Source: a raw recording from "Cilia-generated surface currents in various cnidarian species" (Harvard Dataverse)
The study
The authors applied fluorescent beads to live cnidarians of many groups (corals, anemones, octocorals, hydrozoans, jellyfish and others) to trace any water movement along the body surface, with ciliary currents as the subject. There are usually three specimens or colonies per species, with no recorded treatments or controls.

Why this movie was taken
It is the colony #2 recording of Cladocora cf. caespitosa, a colonial stony coral with polyps in tubular skeletal cups. A concentrated suspension of 63-75 µm beads was applied at an unrecorded time. Beads are the bright dots, clumps or clouds, and discs when out of focus; cilia are not labelled and no tissue stain is recorded. Single-view magnified colour video under red fluorescence lighting; about 11 µm/pixel (inferred). The excerpt has 300 frames, 0.1668 s apart, from 13.0 to 62.9 s of a 71 s video; one frame in 5 is kept and dark margins are cropped. Orientation is unknown, and the round black border is the edge of the optics. Beads can also move by sinking, leftover flow or the animal's own movements, and can stick in mucus; whole-view shifts and focus or brightness changes can come from the camera or operator.

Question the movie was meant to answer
Do beads move relative to the coral surface, and if so where, in what direction and how fast?

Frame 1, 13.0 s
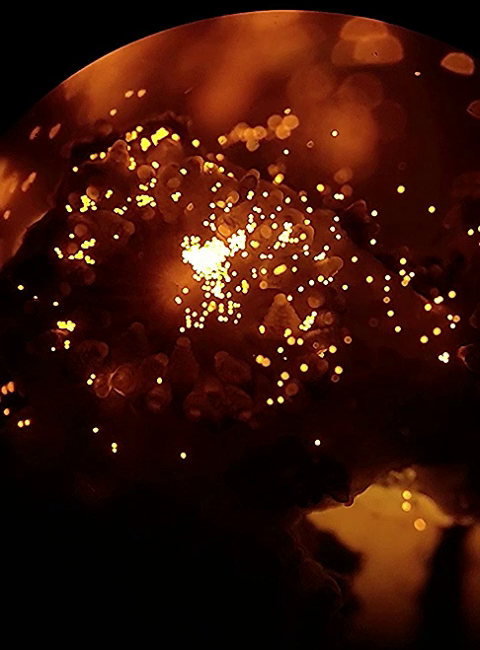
The polyp is open, with short, knob-tipped tentacles forming a crown roughly 3.3 mm across by the inferred scale, around a smaller open oral disc. As in other stony corals, it is a two-layered animal seated in a skeletal cup: an outer epidermis with ciliated, mucus-secreting and stinging cells, and an inner gastrodermis that in *Cladocora caespitosa* houses symbiotic algae. The tissue's dim glow may partly be algal chlorophyll or host pigment, though no stain or spectrum confirms this.

In corals generally, beating epidermal cilia move water and mucus over the surface, stirring the boundary layer, clearing sediment and sometimes carrying food to the mouth, while muscles bend the tentacles. The beads test whether this polyp drives such transport, and in which direction.

Beads have already reached the polyp. The densest heap lies on the central oral disc, probably near the mouth, with others scattered toward one side, among the tentacles and beyond the rim. Small clumps between tentacles could be held by mucus or simply have settled there. The central heap could reflect ciliary gathering, but also where the suspension was released or sinking into a hollow. One frame cannot separate these; sustained bead movement relative to the tentacles would be the useful evidence.

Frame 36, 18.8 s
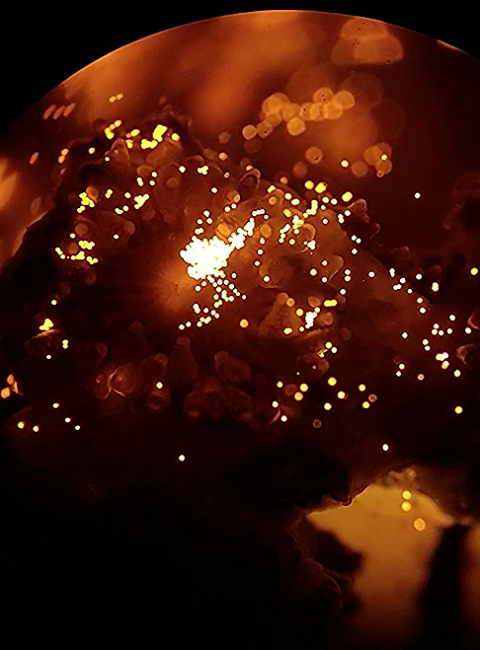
The polyp's surroundings show sustained outward transport: beads on one flank leave the oral disc and pass between or over the tentacles, then continue beyond the rim. A paired clump takes this route at about 0.15 mm/s, and beads farther out average 0.1–0.2 mm/s, with brief peaks near 0.35, by the inferred scale. The tentacles barely shift and trapped clumps among them stay put, so this is neither a whole-view shift nor a tentacle sweep.

Directions also diverge, with beads on the opposite side of the base drifting the other way, which argues against one uniform background current. Epidermal cilia driving water off the disc could do this, as in corals that clear sediment. However, spreading suspension or beads sinking down the raised polyp remain possible.

The disc itself moves beads in two directions. Some of the scatter beside the central heap leaves toward the tentacles, but other beads curve slowly into the heap, mostly at 0.05–0.1 mm/s, so the scatter there thins partly by joining it. Where the heap meets the tentacles on its other side, beads edge outward instead. The heap may therefore be fed as well as held by mucus.

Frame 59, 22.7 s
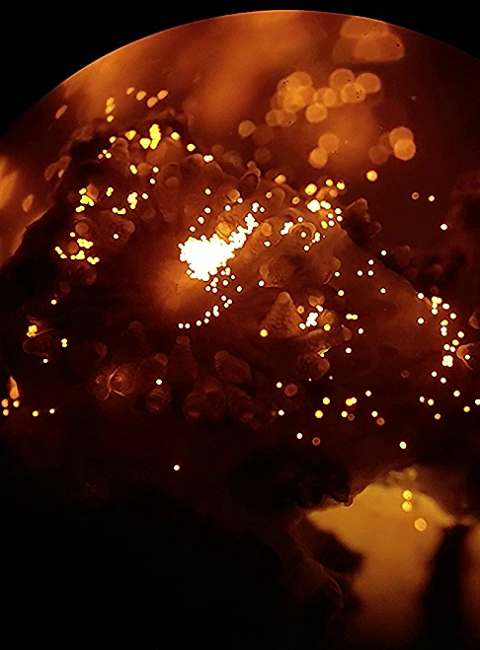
Outward transport from the polyp now looks broadly divergent. Beads cross the tentacle zone on several flanks, and those already beyond the rim keep moving away, typically at about 0.1 mm/s and at most near 0.25 by the inferred scale. On one flank, however, beads outside the tentacles run along the rim and arch over it, so the outflow is not simply radial. Along one part of the rim, successive clumps follow the same path off the disc edge and bunch up at the tentacles. The tentacles barely bend, and bead clumps caught on them stay put, so muscle is not sweeping the beads. A persistent, divergent flow fits epidermal cilia beating outward, though beads sinking down the polyp's sides could add to it.

The oral disc behaves differently. Loose beads on one side of the heap keep drawing into it, so that scatter shrinks by about a third and thins to a curved string while the heap's margin fills out. The side arm toward the tentacles keeps its length and gains beads. The heap therefore takes in beads on one side and pushes them toward the tentacles on the other. Mucus is probably binding these beads, helped by weak local ciliary currents; no ingestion is visible.

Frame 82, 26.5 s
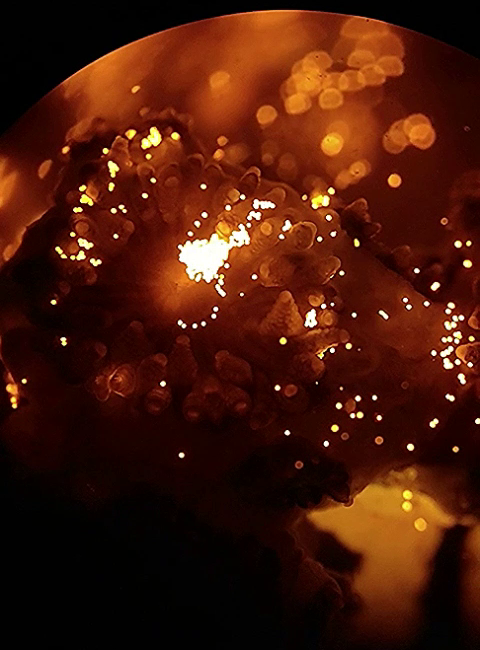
The polyp is now clearing beads from the heap itself, not just the scatter around it. The heap's side arm splits: its base stays with the main mass while the outer clump separates and creeps toward the tentacles, much more slowly than beads beyond the rim. On the opposite side, disc scatter still draws in, so the heap gains on one side while it sheds on the other and changes little in size. Mucus probably binds the core, with loosely held edges released as cilia pull on them.

At the rim, clearance looks stepwise. Beads pack tightly at the disc edge, then a short string leaves and blurs as it moves out of the focal plane. Farther down the flank, a small group travels away at about 0.2 mm/s by the inferred scale, and its members spread apart.

The tentacles barely bend, so ciliary outflow remains the best fit, though sinking may help beads past the edge. The curved string on the disc hardly moves, suggesting weak local flow or mucus adhesion.

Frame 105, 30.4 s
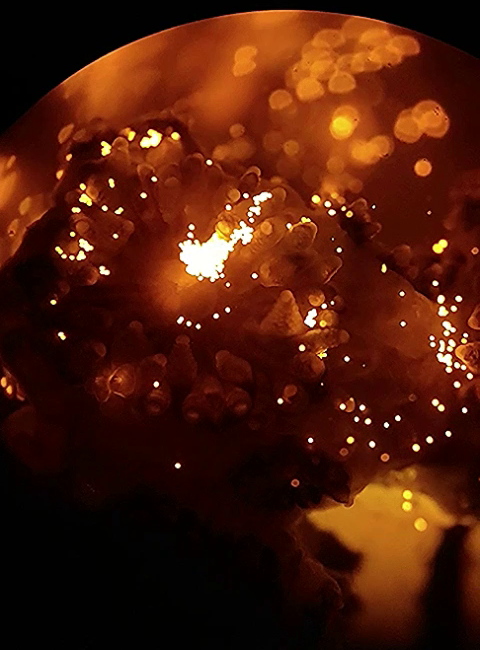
The polyp keeps exporting beads along the same routes, and the rim passage now shows how packed clumps are released. The knot at the disc edge opens into an arc of separate beads by about 28.4 s. Most then blur as they leave the focal plane, while other beads move into the vacated spot. Mucus probably holds each knot until flow past the edge draws it out, although sinking beyond the rim could also pull on it.

Transport is graded. The heap's outer clump creeps into a line aimed at the tentacles at only about 0.03 mm/s, while a lone bead on the flank moves off at roughly 0.2 mm/s (inferred scale). A clump on the opposite flank also shifts outward, and the tentacles stay nearly still, so ciliary outflow remains favoured.

The curved string loosens, so its beads are not firmly glued. Beads also crowd near tentacle-like knobs of what is probably a neighbouring polyp, where opposing flows or mucus might stall them.

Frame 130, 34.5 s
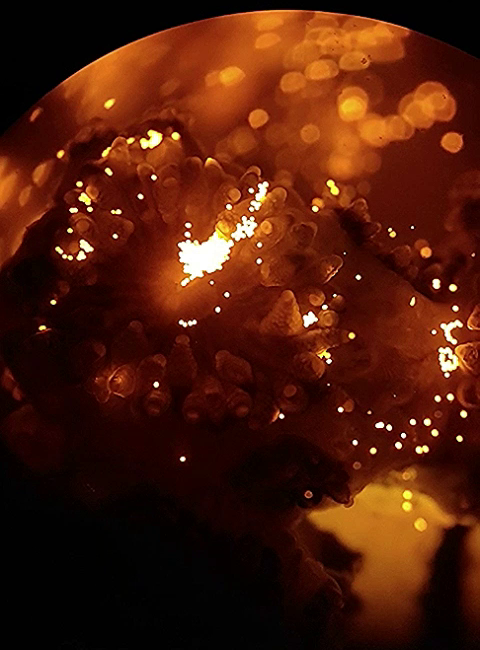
The polyp carries beads inward as well as outward. A small clump leaves the tentacles on the flank opposite the heap's outgoing arm, crosses the open disc and has joined the heap's edge by 34.5 s. It starts slowly, peaks near 0.45 mm/s by the inferred scale, then slows on arrival. On the disc's other side a faint lone bead drifts toward the tentacles, stops at about 32.5 s, then turns back toward the heap at about 0.15 mm/s, so water over the disc also recirculates.

With the tentacles nearly still, epidermal cilia are the likely drive, though sinking into a hollow could contribute. Because material enters on one side while the arm edges toward tentacles on the other, the disc may carry a cross-disc stream rather than only mouthward flow; no ingestion is visible. In black corals, ciliary vortices form beside the mouth and particles are carried toward it and sometimes ejected (PMC13319206), so both directions on one polyp are plausible. Outside the tentacles, beads near the clump's starting flank still drift away, and another rim knot bunches, then disperses.

Beside the probable neighbouring polyp, scattered beads pack into tight clusters around its tentacle knobs, suggesting converging flow or mucus capture.

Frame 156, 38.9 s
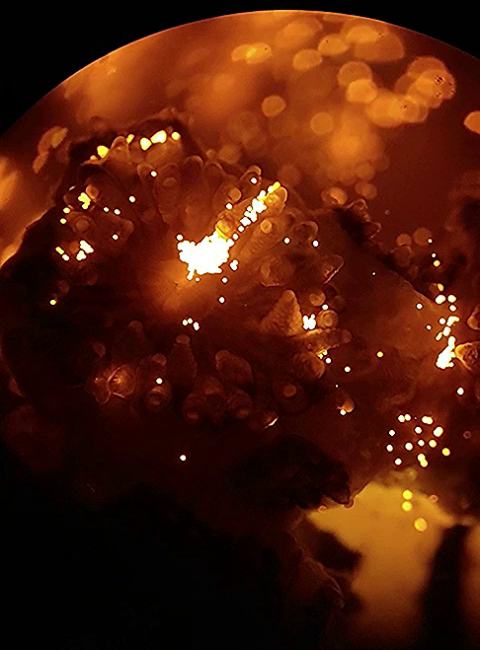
The polyp's cross-disc stream is now delivering the heap's outgoing arm onto the tentacles. The arm stretches into a narrow file, and its leading beads reach a tentacle tip at only about 0.05 mm/s by the inferred scale. On the opposite side of the heap, outlying beads draw in and two disc beads creep toward it, supporting entry on one side and exit on the other. Crowded, probably mucus-bound beads move slowly. Two loose beads beside the arm travel outward through the tentacle zone at averages of about 0.07 and 0.15 mm/s, the faster surging to about 0.24 before it slows.

With the tentacles nearly still, ciliary drive remains likely. Beyond the rim, another clump splits and blurs away, while a lone bead crosses steadily toward the probable neighbour at about 0.23 mm/s. Near that neighbour, scattered beads gather into a looser group and the tentacle-side cluster compacts, consistent with opposing outflows meeting, though settling into the gap is possible.

A bead at the polyp's base swings away from the polyp and back over less than 0.2 mm, as it has done about every 7 s since the recording began. This repeated local path argues against uniform drift and fits a small eddy or a mucus tether. In *Porites*, near-tissue vortices 0.2–0.5 mm across disappear when the cilia are arrested (PMC7200650), but cilia are not visible here.

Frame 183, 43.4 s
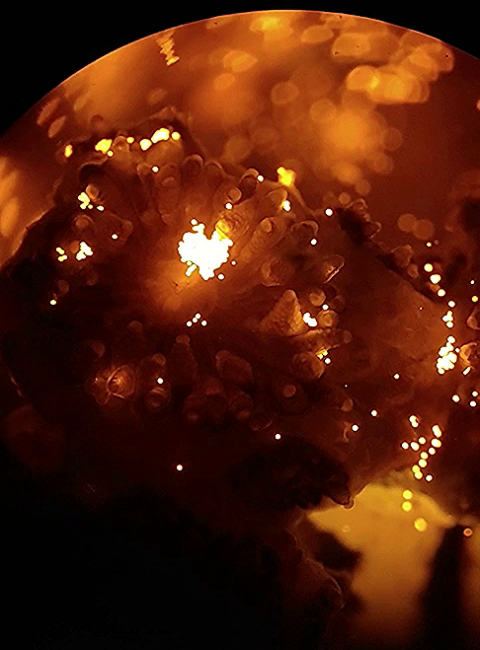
The polyp finishes expelling the heap's arm. The arm breaks from the core, bunches at a tentacle tip, then passes over it in at least two packets, the first by about 39.7 s and the larger at about 42.7 s. Each blurs once beyond the tip, and a few beads lag there. The trailing beads average about 0.17 mm/s (inferred scale), faster than the earlier creep, so the arm probably sped up once its mucus links to the core gave way. The other tentacles stay nearly still, but this one changes outline for about a second as the larger packet leaves, which may be a small flexure or only the beads' light shifting across it. Ciliary outflow therefore remains likely, and sinking may help past the tip.

The core stays put and is still being fed: on the side away from the exit, two disc beads drift into its edge at about 0.05 mm/s. Release is piecemeal and partly balanced by this entry.

Two loose beads beside the arm continue outward at about 0.1 mm/s, one curving around a tentacle. Near the probable neighbour, an approaching bead slows, the loose group narrows into a chain, and other beads file along the gap between polyps at about 0.1 mm/s. Opposing outflows probably meet there and turn sideways, so my stalling picture was too static. The base bead swings outward again, as in earlier cycles.

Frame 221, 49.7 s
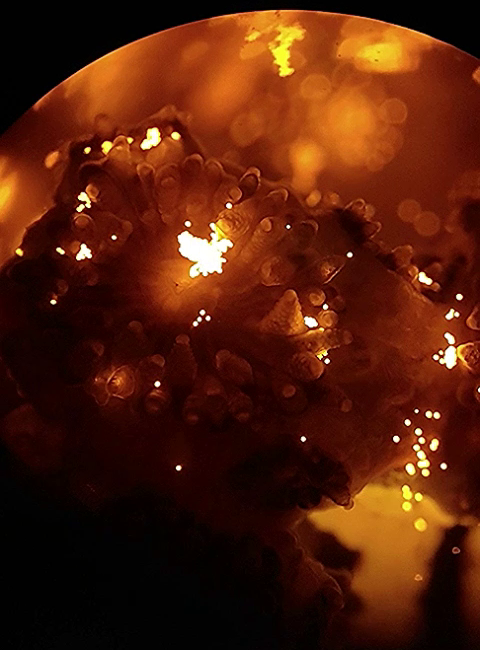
The polyp keeps using the same exit after the heap's arm has gone, so clearance there continues beyond that one event. The arm's last stragglers pass over the tentacle tip by about 45.5 s, then blur beyond it. A bead from the heap's edge then peels off and heads between the neighbouring tentacles, peaking near 0.2 mm/s (inferred scale) before almost stopping among them at 49.7 s. Still tentacles favour ciliary drive, with speed falling where flow is obstructed or mucus catches. The core reshapes but remains, probably mucus-bound, while the four string beads on the disc barely creep. On another flank, a bead leaves a trapped clump.

In the gap, two beads from the polyp's flank join the sideways file, and part of the chain packs tightly, consistent with meeting flows or mucus capture.

The base bead moves toward the polyp, then returns, continuing its roughly 7 s swing, perhaps in an eddy. A coherent, possibly mucus-bound string passes sideways beyond the rim, so background flow also contributes there.

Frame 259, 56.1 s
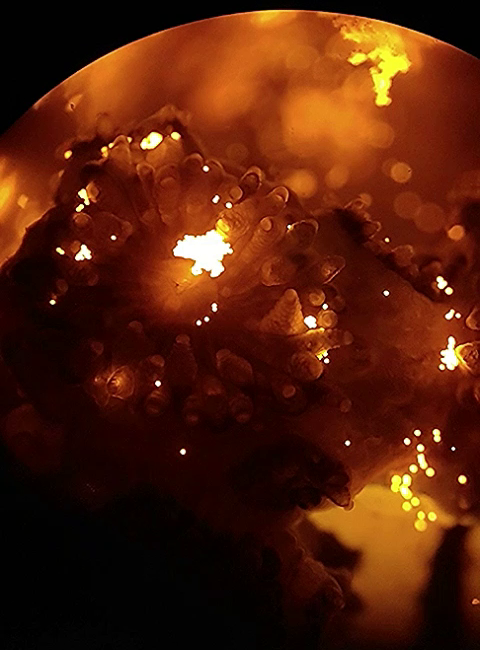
The polyp still exports beads piecemeal from its central heap, now through more than one gap between tentacles. One edge bead slips out at about 0.27 mm/s (inferred scale) and disappears near a tentacle tip by about 55 s. Another starts slowly, then passes farther around the crown; two stall among the tentacles. With the tentacles nearly still, ciliary flow drawing beads off a mucus-held core remains likely. Beads also move around the heap: along much of its margin they creep anticlockwise as viewed, and a faint particle crosses the disc inward to it at nearly 0.2 mm/s. The disc string lines up, then stretches toward the heap. Together these suggest a slow circulation over the disc, with entry on one side and exit on the other.

The gap between polyps gives the clearest evidence yet of converging flow. A rim clump loosens and travels outward while a lone bead edges back, and they gather together. Farther along, a bead comes back from the neighbour's side at about 0.17 mm/s and slows at the file. Another heads toward the gap at a steady 0.13 mm/s, while one near the base accelerates toward it, reaching nearly 0.2 mm/s.

The base bead again moves toward the polyp, consistent with local recirculation. Beyond the rim, defocused clumps drift outward while the coherent string moves sideways, so background flow alone cannot explain both unless it varies with depth.

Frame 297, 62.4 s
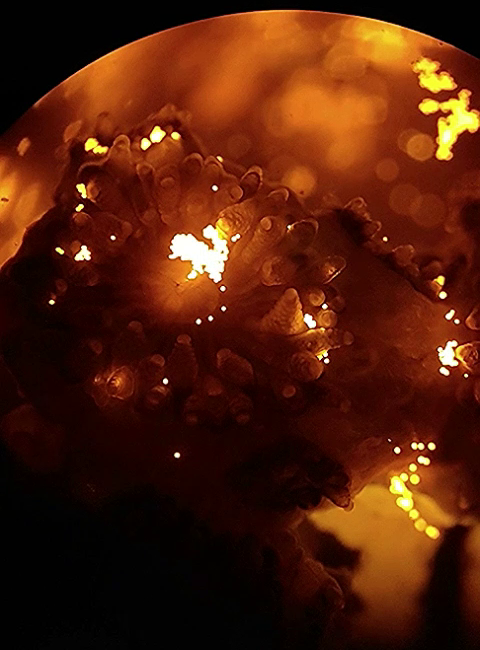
The polyp now brings beads back onto its disc as well as exporting them. Three beads that had stalled between the heap and the tentacles start moving inward at about 57.5 s. By about 62 s the single one has rejoined the heap's edge, while the pair, at roughly 0.25 mm/s (inferred scale), is being carried around the heap toward the side facing the mouth. Beads along the heap's margin move the same way, anticlockwise as viewed. With the tentacles still, this looks like a recirculating ciliary flow over the disc, which would help explain why the heap persists.

Export continues beside it. The heap becomes notched and sends a new arm toward the nearest tentacles, and at about 61 s a bead breaks from it, passes close to the returning single bead, and travels outward at roughly 0.3 mm/s. Opposite directions so close together suggest layered or swirling flow, or beads at different depths. The disc string stretches toward the heap at about 0.04 mm/s; no ingestion is visible.

In the gap, beads arriving from the polyp at about 0.1 mm/s and one drifting back from the neighbour's side, briefly at 0.17 mm/s, converge on the group, which narrows into a chain, though another small bead travels on past it. Flow from the neighbour is likely, although its cilia are unseen.

The base bead moves away, then returns, so a small eddy or mucus tether is plausible. Outside, the coherent string drifts at 0.1–0.2 mm/s across the path of a defocused outward-moving bead, suggesting ambient flow adds to transport.

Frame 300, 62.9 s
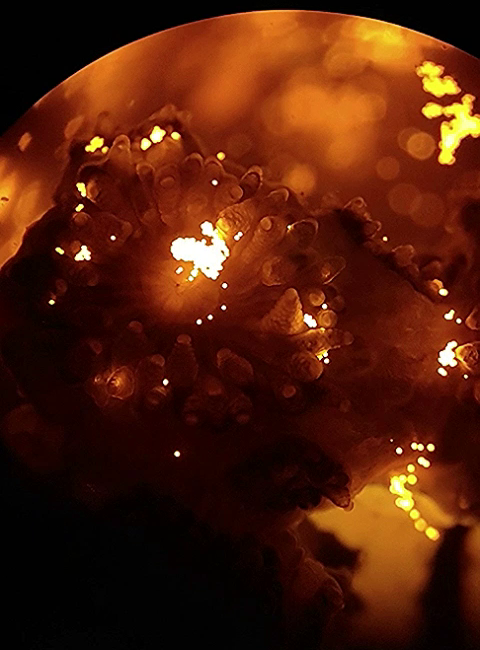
The polyp is still moving beads in both directions over its disc in this last half-second. A lone bead between the tentacles slides steadily outward at about 0.15 mm/s (inferred scale), while one ahead of it emerges brightly past the rim. On the heap's other side, the pair that came back from the tentacles keeps sweeping around it toward the mouth side at nearly 0.3 mm/s, and beads on that margin move the same way. The heap's arm creeps toward the tentacles with a detached doublet beside it, and the nearest string bead draws toward the heap at roughly 0.07 mm/s while the others barely move. With the tentacles still, cilia driving a circulating flow around a yielding, probably mucus-bound mass remain the best explanation.

Beside the neighbour's tentacle knob, a bead fades within the interval, probably passing behind it or out of focus rather than being captured. The chain in the gap scarcely changes.

Outside, the coherent string drifts at about 0.17 mm/s while nearby defocused beads hardly move, so ambient flow probably varies with depth. Overall, the movie supports outward transport across the tentacles together with inflow and recirculation on the disc, but unseen cilia leave the contributions of sinking and residual flow unresolved.

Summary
The polyp moves particles while its tentacles stay nearly still, so muscle is not sweeping them. The likely engine is epidermal cilia working with mucus, though neither is visible here. At 13.0 s beads cover one side of the disc and crown, with a dense heap on the disc. By 26.5 s much of the crown's scatter has gone outward between and over the tentacles, while part of the loose scatter on the disc has drawn into the heap, which is probably bound by mucus. Around 30–34 s a clump crosses the disc from the opposite flank and joins the heap. The heap's arm stretches onto a tentacle by 38.9 s and passes over it in packets at about 39.7 and 42.7 s. Single beads then peel off. From about 57.5 s, three beads that had stalled near the tentacles come back to the heap, two of them sweeping around it toward the mouth side, as a new arm forms and another bead leaves. Beads leaving this polyp meet others beside a probable neighbour, pack near its tentacles and form a chain in the gap by 62.9 s. No ingestion is visible.

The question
Partly answered. Beads clearly move relative to the coral surface: disc and crown beads move past nearly still tentacles. Outward movement dominates across the tentacle zone and beyond the rim. On the disc, beads enter the heap from one side, leave toward the tentacles on another, and circulate slowly anticlockwise (as viewed) around its margin. Loose beads average about 0.05–0.2 mm/s, with peaks of 0.3–0.45; crowded ones creep at 0.01–0.05. All speeds rest on the inferred scale and a single projected view. The cause is less certain. Sinking may help beads past the rim, and the coherent string drifting sideways outside (49.7–62.9 s) shows ambient flow. Without visible cilia or a dead control, ciliary drive is likely rather than proven. Near-surface ciliary flows of about 0.27–0.34 mm/s measured in black corals (PMC13319206) are fast enough.

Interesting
1. The disc flow is asymmetric and partly closed: beads enter the heap from one side, leave from another, and some that reach the tentacles return (57–62 s). A recirculating flow could keep a heap beside the mouth without firm attachment. Recordings of two other colonies also end with a persistent bead pile beside the mouth while scatter thins around it. Confidence is moderate, as tilt and depth could mimic circulation. Rotating the colony and using near-neutral tracers would test it.

2. Beads from two sides converge and line up between polyps (49.7–62.9 s). Opposing outflows could make a shared drain, or a trap that returns waste; in black corals, ciliary flow can form counter-rotating vortices between neighbouring polyps (PMC13319206). Confidence is moderate for convergence and low for the neighbour's role. Particle velocimetry before and after arresting cilia, for example with orthovanadate as used in *Porites* (PMC7200650), would help.

3. One bead at the polyp's base swings back and forth over less than 0.2 mm about every 7 s throughout the recording. It may ride a small stationary eddy seen nearly edge-on, or be tethered by mucus. Ciliary vortices in *Porites* are 0.2–0.5 mm across and vanish when cilia are arrested (PMC7200650). Confidence is low with a single bead; a side view with smaller tracers would separate an orbit from a tether.

